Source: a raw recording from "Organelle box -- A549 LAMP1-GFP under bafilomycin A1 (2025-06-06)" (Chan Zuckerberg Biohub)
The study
Live, uninfected A549 human lung adenocarcinoma cells, GFP-tagged at the endogenous LAMP1 gene, were given bafilomycin A1 (5 or 50 nM), a drug that blocks lysosomal acidification, or the vehicle DMSO, and imaged from about 3 h or about 20 h after treatment.

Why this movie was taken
It is one of nine fields from well 02 (5 nM bafilomycin A1, given 20 h before the first frame), part of a set comparing dose and treatment time; fields of one well may overlap and are not independent replicates. Panels: top left, LAMP1-GFP (lysosome marker); top right, brightfield, one plane; bottom left, nuclear stain; bottom right, merge, GFP green and nuclei magenta. Spinning-disk confocal, 0.349 µm per pixel. Only 4 frames, at 20, 21.65, 22.65 and 23.65 h after treatment, so cells can move, divide or detach unseen between them. GFP is a maximum projection that may not span the cells' whole depth. Fluorescence is reduced in size and shown with fixed contrast and gamma 0.7; the brightest parts can saturate. Bleaching, drift and focus are uncorrected. The field was not chosen for its content and may be uneventful.

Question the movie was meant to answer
How do the distribution and appearance of LAMP1-GFP, and the cells themselves, look from 20 to 23.65 h after 5 nM bafilomycin A1, and does anything change between frames?

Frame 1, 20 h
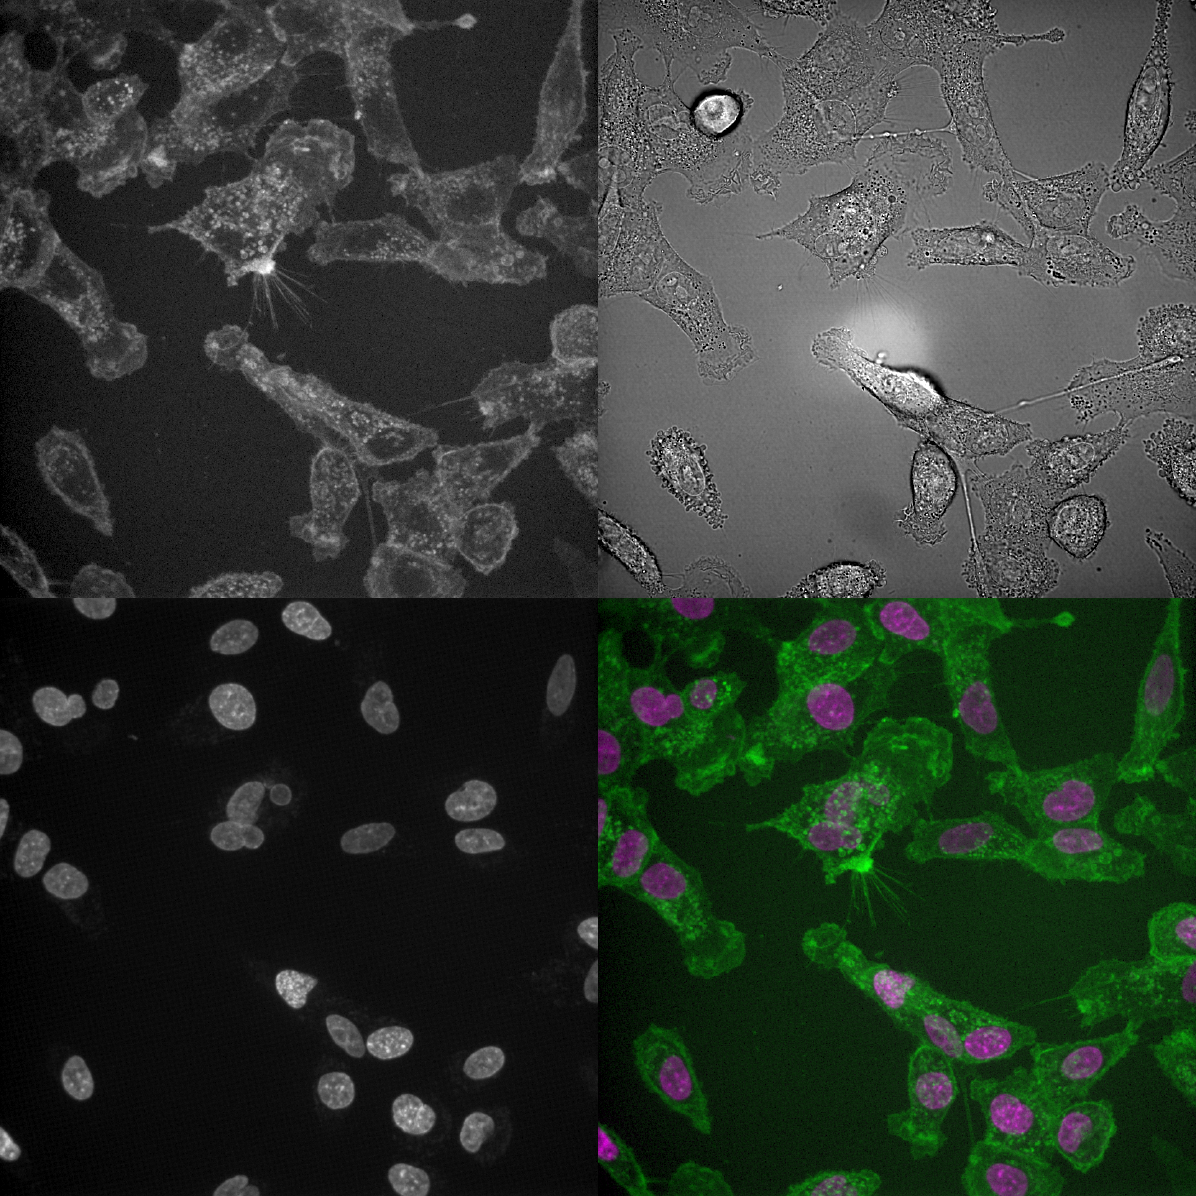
These A549 cells rely on lysosomes to digest material from endocytosis and autophagy. The V-ATPase pumps protons into the lysosome so that its acid hydrolases can work, and LAMP1, a heavily glycosylated protein, lines the organelle's membrane. Bafilomycin A1 blocks this pump; in other cells that alkalinises the lumen and impairs degradation (PMC7189491). LAMP1-GFP reports where LAMP1-bearing membrane is, not its pH, so loss of acidity cannot be read directly here.

After 20 h at 5 nM, most cells are still attached and spread, with intact nuclei. LAMP1 marks many modest puncta scattered through the cytoplasm, larger and denser in one big cell, and also outlines margins, ruffled lamellae and the retraction fibres trailing from that cell. In vehicle-treated fields of the same age, puncta stand out more brightly and often crowd beside the nucleus, and hold nearly 40% of the cellular LAMP1 signal against about a quarter here. This suggests that the drug shifts LAMP1 toward diffuse or surface membrane, perhaps through exocytosis or altered recycling, though only single wells are compared.

Several cells carry a margin beaded with small rounded blebs, which vehicle-treated cells also show. The big cell holds two nuclei, one lobed, and a round nuclear body about 7.5 µm across, suggesting an earlier faulty division. Near the upper left, one cell has rounded up over a small nucleus and may be stressed or loosely attached.

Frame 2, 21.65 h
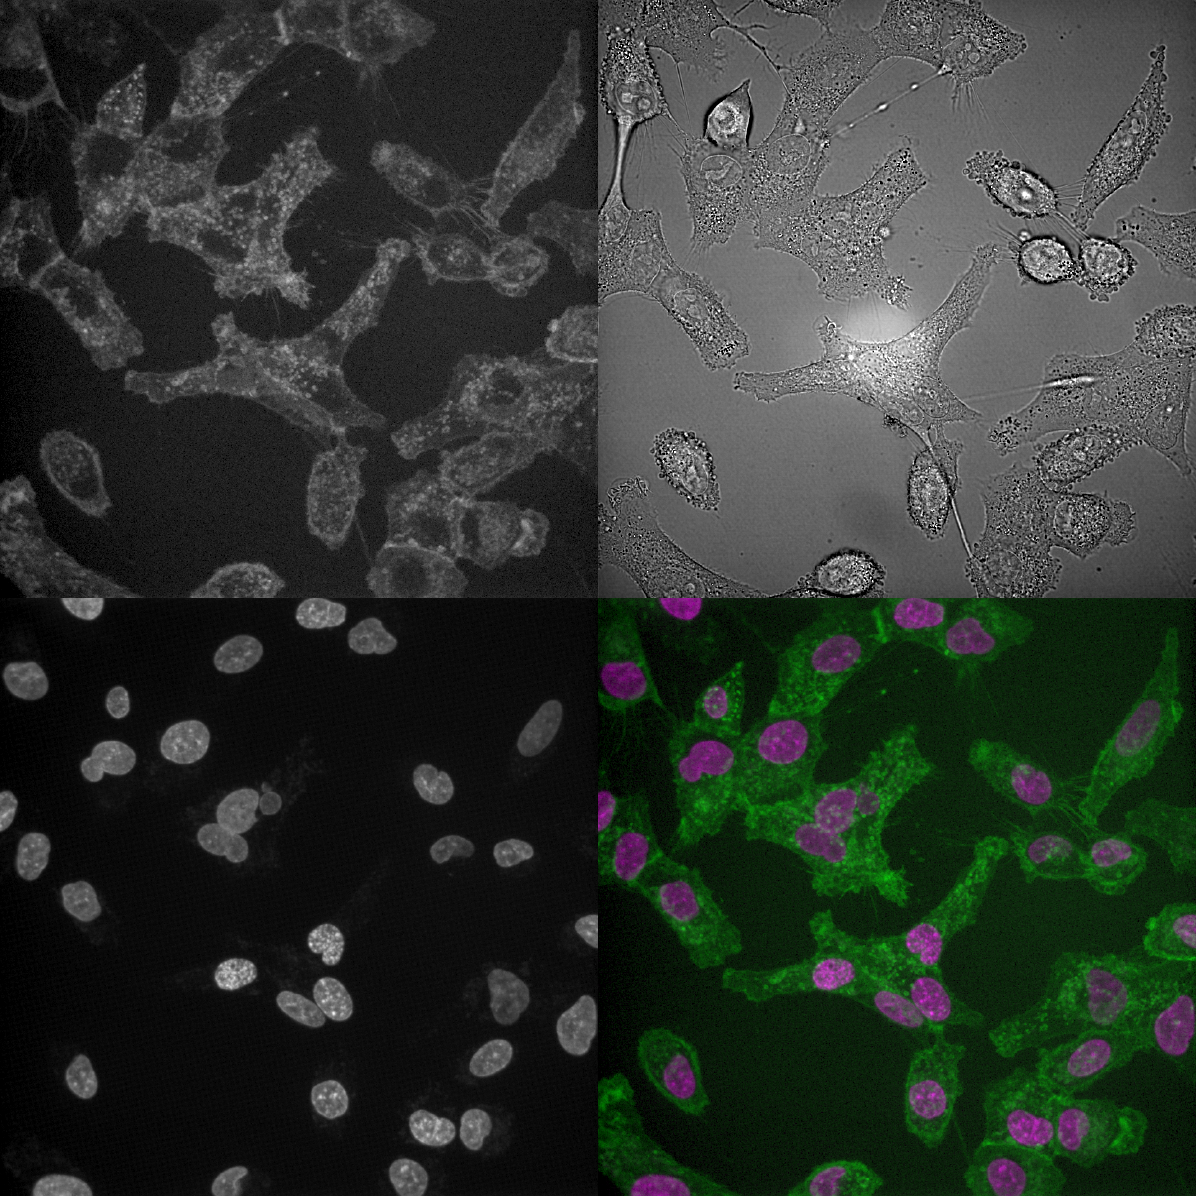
The cells are still remodelling their adhesions and moving, so more than 20 h of 5 nM bafilomycin A1 has not stopped the actin-based machinery or visibly exhausted them. The multilobed cell has lost its broad ruffled lamella and the bright LAMP1 knot where its retraction fibres met. It now has a narrower arm and a wider base while its nuclei have barely moved, so it changed shape more than it migrated; a fine strand now points from a nucleus toward the round nuclear body. To its right, three cells have pulled into compact bodies with blebbed margins, linked by thin fibres, probably through contraction faster than adhesion release. In one, the dim nucleus, smooth and oval before, is now smaller in outline and bent, so bending accompanied compaction. The rounded cell near the upper left has become teardrop-shaped, with a tip that may still be anchored.

In the central cluster, where a tall mound held one coarsely speckled nucleus, the cells have flattened and two similar nuclei lie in diverging arms. Each is about as large and as heavily stained as the single one was, whereas a division should have shared its DNA between them. One nucleus hidden above another, now spread apart, is therefore likelier than an unseen division.

LAMP1 puncta remain dispersed, without clear swelling or perinuclear clustering. GFP is somewhat dimmer, as it is in vehicle-treated fields.

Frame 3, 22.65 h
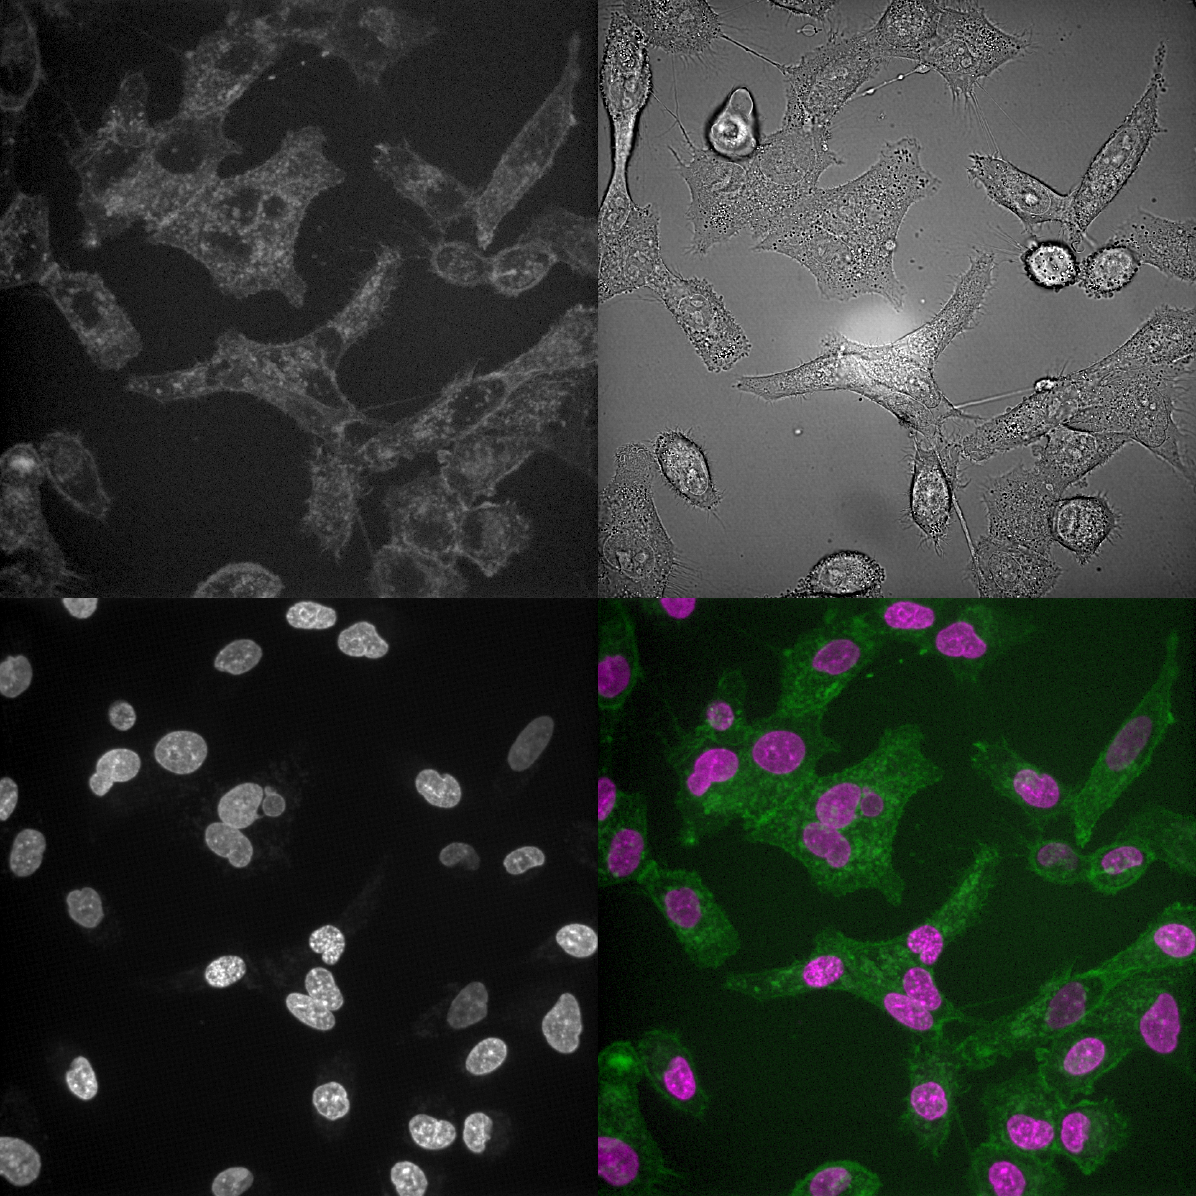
The cells keep cycling between contraction and spreading, so the compaction seen an hour ago was at least partly reversible. The multilobed cell has filled the gap between its arms with a broad, smoother sheet, probably through renewed actin-driven protrusion, while its lobes and nuclear body stay together. Of the three compact cells to its right, one has flattened against its elongated neighbour, but the lower two remain rounded. Farther down, a cell has stretched into a spindle toward the central cluster, and its dim nucleus has moved about 14 µm the same way.

At several margins, the rounded blebs have given way to fine spikes, either filopodia or retraction fibres, perhaps as cortical tension or adhesion changes. In PC-3 cells, V-ATPase inhibition instead reduced filopodia and migration (PMC5703614); vehicle-treated A549 cells also swap blebs for fibres, so the change need not come from the drug.

The teardrop cell has rounded again and now carries a smooth, rounded bleb outlined by LAMP1. Its small nucleus is intact, so stress remains possible but death is not shown. The two speckled nuclei stay apart in their arms.

LAMP1 remains dispersed but dimmer. Most nuclei stain more strongly without shrinking and stay sharp, so dye uptake fits better than chromatin condensation. Vehicle-treated cells lose at least as much GFP, so this is not evidence of drug-driven lysosome loss.

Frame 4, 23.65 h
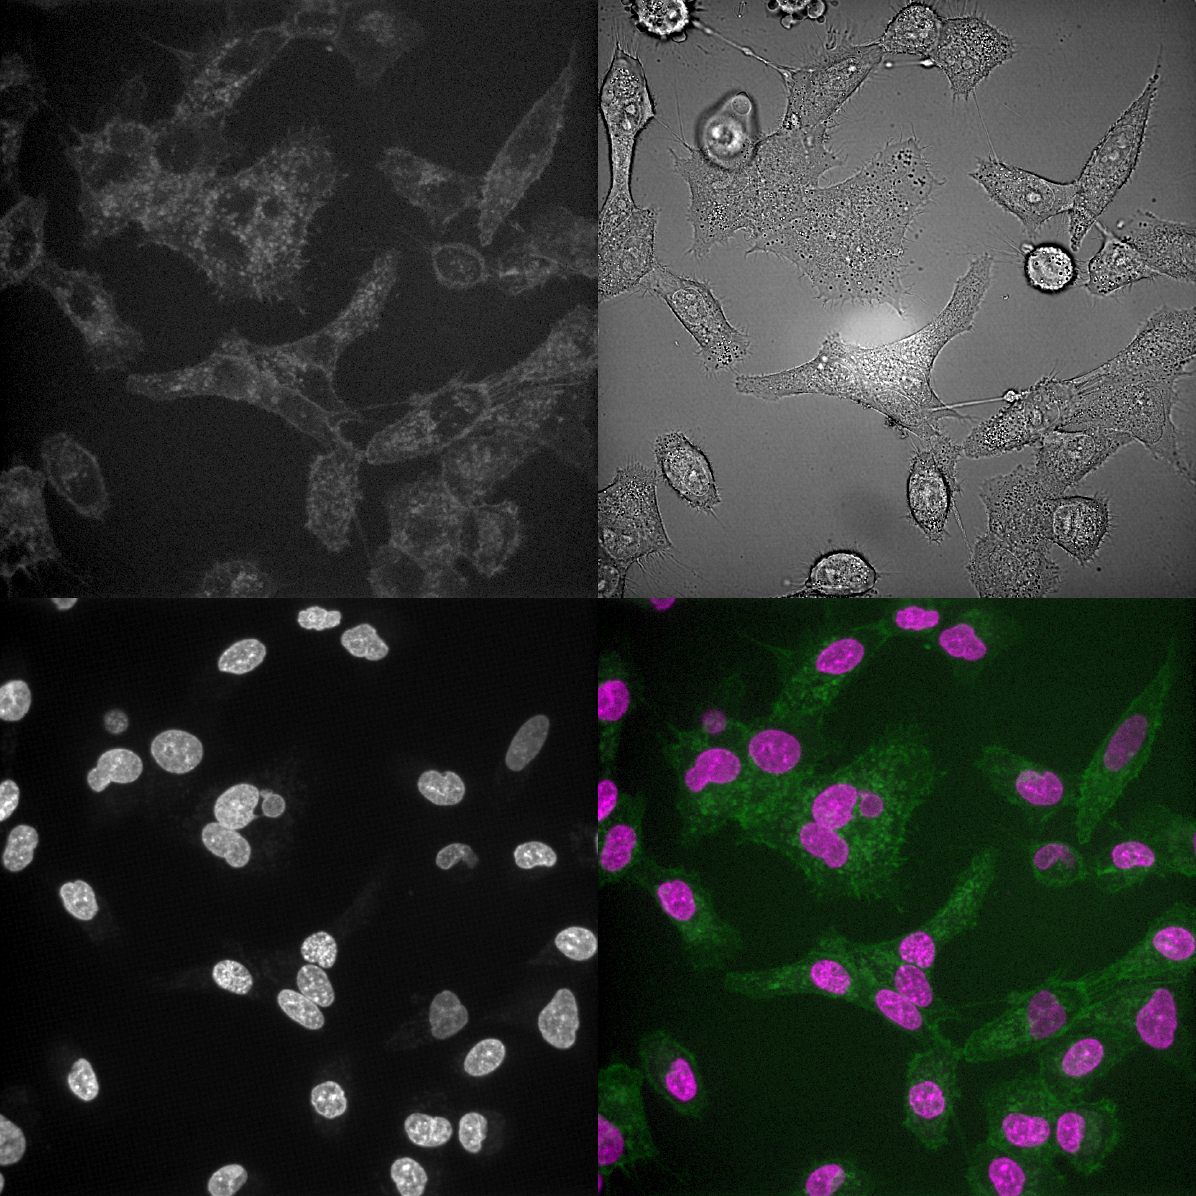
Most cells remain attached and motile nearly 24 h into 5 nM bafilomycin A1, but their responses are diverging. The multilobed cell has drawn in its lower tail and is broader and rounder, with fine spikes fringing its edge, as on many neighbours, and its nuclei held together. Of the two round cells to its right, one has respread, while the other stays round around a dim nucleus that is still bent. The spindle cell's nucleus has moved farther toward the central cluster.

The former teardrop cell keeps its rounded bleb, and its outline has blurred. Its nucleus is fainter while most others brighten, and its LAMP1 has almost faded from view. It is probably lifting out of the focal plane, which fits detachment, though death isn't shown. At the top edge, one cell has rounded up on a long fibre beside a cluster of blebs. This could be stress, death or division; the cells are cut off.

In vehicle-treated fields at this time, most cells have rounded and blebbed over shrunken nuclei. The few rounded cells here therefore need no drug explanation; stress from imaging or handling is possible, and this field looks better preserved than its vehicle counterpart. LAMP1 puncta remain dispersed, without consistent swelling or clustering. The signal has roughly halved since 20 h, a loss that vehicle cells match or exceed, so bleaching probably contributes.

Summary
Lysosomes need V-ATPase proton pumping to digest cargo; elsewhere, bafilomycin A1 blocks this pump and impairs degradation. LAMP1-GFP marks the lysosomal membrane, not its acidity, so this movie shows where the compartment lies in A549 cells rather than whether it works.

At 20 h, most cells are spread, with dispersed LAMP1 puncta and LAMP1 along margins, ruffles and retraction fibres. By 21.65 h, the multilobed cell has lost its broad ruffled lamella and three neighbours have compacted, one with a newly bent nucleus. At 22.65 h, the multilobed cell has spread a sheet between its arms and one compact neighbour has flattened. By 23.65 h, a second has respread while the third stays round, so adhesion and contraction remain active and often reversible. Margins beaded with blebs at 20 and 21.65 h become fringed with fine spikes by the last two frames. The small rounded cell is a teardrop at 21.65 h, carries a bleb from 22.65 h and blurs at 23.65 h, probably while lifting off. Another cell rounds up at the top edge. No division is caught directly.

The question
All four frames show mostly attached, spread cells with intact nuclei and dispersed LAMP1 puncta, without consistent swelling or perinuclear clustering. Against vehicle-treated cells of the same age, puncta stand out less and carry less of the cytoplasmic LAMP1 (about 26% against 37–40%; about 21% at 50 nM), while margins are relatively prominent. That ordering fits a drug effect on LAMP1 distribution, but rests on one well per condition, and the onset is missed.

Between frames, cell shape changes clearly. LAMP1-GFP falls to roughly half by 23.65 h, but vehicle-treated cells dim at least as much, so the loss is not specific to bafilomycin; bleaching is likely. The nuclear stain brightens in both, without nuclear enlargement or shrinkage here, probably from dye uptake. Most vehicle-treated cells round up and bleb by 23.65 h, so rounding here cannot be assigned to the drug, and the vehicle's late frames are a poor healthy baseline.

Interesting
1. The multilobed cell keeps a separate, dimmer nuclear body in every frame, and from 21.65 h a fine strand points toward it from a main nucleus. At about 7.5 µm, roughly half a main nucleus's width, it is large for a micronucleus, usually defined as at most a third of the nucleus (PMC7072510), so it may be an accessory nucleus from faulty division. Vehicle-treated cells can also have several nuclei, so a drug link is speculative. Lamin staining and counts against DMSO would test it.

2. One coarsely speckled nucleus in the central cluster at 20 h is followed by two in diverging arms from 21.65 h. Each is nearly as large and as stained as the first, so a stacked pair of nuclei spreading apart is likelier than division; my confidence is moderate, because dye uptake varies. Imaging every 5 min with a histone reporter would decide.

3. Blebs give way to spikes at many margins, in vehicle-treated cells as well. This could reflect a shared change in cortical tension as imaging proceeds, whereas V-ATPase inhibition reduced filopodia in PC-3 cells (PMC5703614). The shape change is clear, its cause unknown. Actin and membrane reporters, with wells imaged once only as controls, would separate light stress from the drug.

